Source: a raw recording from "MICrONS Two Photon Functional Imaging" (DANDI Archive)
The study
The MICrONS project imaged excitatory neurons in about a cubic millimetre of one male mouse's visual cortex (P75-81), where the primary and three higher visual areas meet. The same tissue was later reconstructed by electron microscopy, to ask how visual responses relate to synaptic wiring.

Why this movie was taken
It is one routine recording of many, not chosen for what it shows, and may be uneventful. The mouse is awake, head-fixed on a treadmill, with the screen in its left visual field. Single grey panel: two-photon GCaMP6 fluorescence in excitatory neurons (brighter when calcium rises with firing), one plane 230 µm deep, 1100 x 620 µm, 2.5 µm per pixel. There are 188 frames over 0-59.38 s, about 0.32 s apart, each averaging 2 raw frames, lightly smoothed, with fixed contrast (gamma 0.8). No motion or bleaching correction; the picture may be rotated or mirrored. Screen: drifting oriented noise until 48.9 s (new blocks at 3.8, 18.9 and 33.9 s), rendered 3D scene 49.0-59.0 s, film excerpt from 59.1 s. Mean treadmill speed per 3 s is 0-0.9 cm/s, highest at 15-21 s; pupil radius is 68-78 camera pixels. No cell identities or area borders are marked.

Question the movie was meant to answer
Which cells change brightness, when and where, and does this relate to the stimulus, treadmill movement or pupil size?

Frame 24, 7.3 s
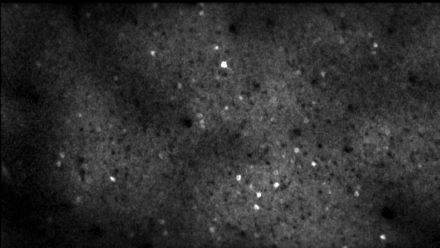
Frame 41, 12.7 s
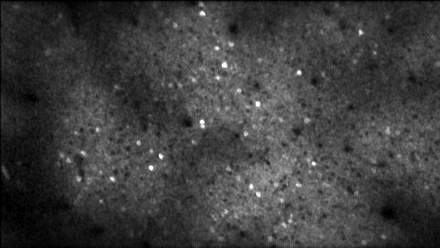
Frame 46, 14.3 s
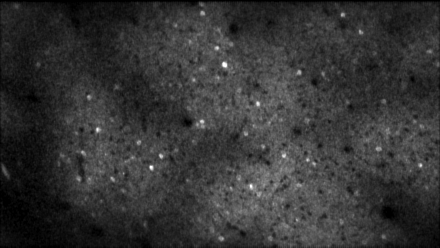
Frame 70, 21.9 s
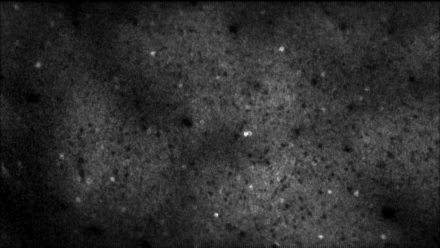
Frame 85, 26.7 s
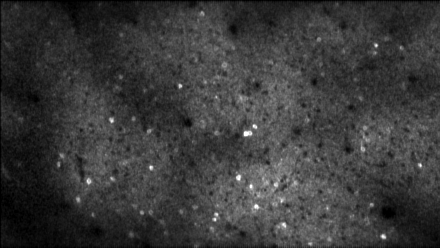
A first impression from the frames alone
Two cells hold plateaus of roughly 13 s each, across a noise-block change, and one starts as the other ends. The upper-middle soma is bright in nearly every sampled frame from about 2.5 to 15 s, across the 3.8 s block, with one dip near 11.7 s. The central cell is only a faint ring at 12.7-14.3 s, is bright by 15.2 s and stays bright until about 28.6 s, across the 18.9 s block. GCaMP6 decay takes about a second, so both need repeated spiking. As I recall the published MICrONS noise design, direction changes about once a second within a 15 s block. If that holds here, a 13 s plateau spans most directions and cannot be simple direction tuning. Slow intrinsic persistence, a recurrent state or high spontaneous firing are possible (inference). The handover near 15.2-15.6 s may be chance.

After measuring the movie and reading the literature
Two neurons' long glows are clustered, clipped bursts
Two mouse visual-cortex neurons each stayed bright for about 15 seconds, but this was a cluster of separate activity bursts whose tops were cut off by the display's brightness limit, and the apparent hand-over between them was a roughly three-second overlap no different from chance.

Two superficial visual-cortex neurons seem to switch on for about 13 s each during drifting noise, the second starting as the first stops. The long bright epochs are there; the flat plateaus and the hand-over are not.

Above 40% of its displayed maximum the upper cell (A) is bright from 1.6 to 16.5 s and the central cell (B1) from 14.6 to 30.8 s. At 50% each splits in two and at 60% A splits in three. Both reach the display ceiling, A in 34 frames and B1 in 47. Rim pixels that never saturate show bursts: three in A, and five peaks between 15 and 27 s in B1. The indicator's decay is about 2 s, so such bursts merge.

Excerpting and contrast therefore shape what was seen. Across six movies, 15 of 16 ROIs with epochs of 12 s or more are clipped, and never-clipped ROIs rarely reach 8 s, although brighter cells may also be more active. Averaging two raw frames is too short to matter (inference). Clipping is not the whole story: at 55% none of 24 control cells reaches 13 s, and A's estimated ceiling is about 58% of its peak.

What remains is clustering. In both cells bursts crowd together more than shuffles allow, in all 16 versions of the test (p at most 0.017). A is nearly silent through two further blocks, each showing all 16 directions, which simple direction tuning does not predict. B1's block shares fit direction tuning, and its activity may partly follow running. The cells were picked by eye; 8 of 157 active ROIs cluster at p<0.01 where 1.6 are expected. The cause (slow gain, noise content, or an intrinsic state) is untested, because direction order, seeds and unclipped data were not supplied.

The hand-over fails. B1 rises at 12.7 s, the frame in which A rises again during a field-wide brightening. They overlap for about 3 s, and 34% of circular shifts overlap as little.

One other movie shows the same field about 10 µm deeper. The matched places show only short epochs, and a neighbour has clipped bouts of up to 9.5 s.

The source paper did not report this in the passages read. The nearest known result is slow firing-rate change in single neurons of mouse frontal cortex. These are two ordinary examples of clustered firing, made to look like plateaus by clipping and slow decay.

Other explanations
1. Intrinsic persistent state (about 10%). For: clustering p at most 0.017; A stays above 40% for 15 s. Against: separate bursts with deep troughs; no long epoch at the matched places in another session. Not directly testable.

2. Pure direction tuning (about 10% for A, 30% for B1). For: in simulation, runs of at least 13 s occur in 30-48% of direction-tuned cells at 40% clipping. Against: only 6-13% at 60% clipping, nearer A's estimate, and at most 0.2% unclipped. A's block shares are 0.73/0.14/0.13 against a simulated 99th percentile of 0.63; B1's 0.43/0.44/0.13 are within range.

3. Running or arousal (about 20% contribution for B1, under 5% for A). B1 r=0.64 and B2 r=0.67 with 3 s treadmill bins, shift p=0.05, the minimum possible with 20 shifts. But B1 starts before the 15-21 s running bins and outlasts them by about 8 s. A r=0.07; pupil not significant in any of 4 cells. Population: 27 of 314 ROIs fit best at zero shift (19.6 expected), and other shifts reach 35.

4. z drift (under 5%). Local texture correlates with the cells at 0.09 and -0.06. A's local texture correlation does drop to 0.66 in the last 10 s, after the event. Neighbours change independently.

5. Real alternation of A and B1 (under 5%). Overlap p=0.34; one example; both rise at 12.7 s.

6. Contamination of B1 by touching B2 (minor). B2 bursts at 17.8 and 26.7 s coincide with parts of B1's, but B1 is bright when B2 is dim (frames 49-55, 75-80).

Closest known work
Nearest: PMC6458908 (opened, passages), Okun et al. 2019: single neurons in mouse frontal cortex change firing rate over tens of seconds, largely linked to arousal. Same: slow single-cell rate change in awake head-fixed mice. Differs: electrophysiology, frontal cortex, hours of data; no pupil link found here.

PMC8397750 (opened, passages): V1 neurons fire in sparse episodes with stable timing and variable gain. Differs: repeated movie, episodes of about 0.6 s, change across weeks.

PMC8060029 (opened, passages): spikes to fluorescence in GCaMP6 transgenic mice; decay lengthens with spike number. Differs: anaesthesia, high resolution, no display clipping.

PMC11373856 (not opened, abstract only): spiking timescales along the mouse visual hierarchy.

PMC11981939 and PMC11981947 (opened, passages): same dataset or stimulus, no such result seen.

Left as new: only two further examples, from one minute, of burst clustering under this noise stimulus.

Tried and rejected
- Hand-over: circular shift and onset counts, not above chance.
- Treadmill and pupil: nothing for A; floor-level p for B1 and B2; no clear population effect.
- z drift: no relation to the cells.
- Clipping as the complete explanation: rejected after the 55-60% clip results.
- Strict rim control: only 1 cell qualified, relaxed to 24.
- Extrapolated true peaks (A 17,490, B1 12,179): uncertain, since B1's barely exceeds its ceiling; A's is reported because it counts against full clipping.
- Decay constant as the source of clustering: 1.5-3 s gives the same result.
- Matching to rec_15988237 and rec_15988229: no match; the other two movies were not tried.
- Literature searches: no report of this pattern found; limited in number.

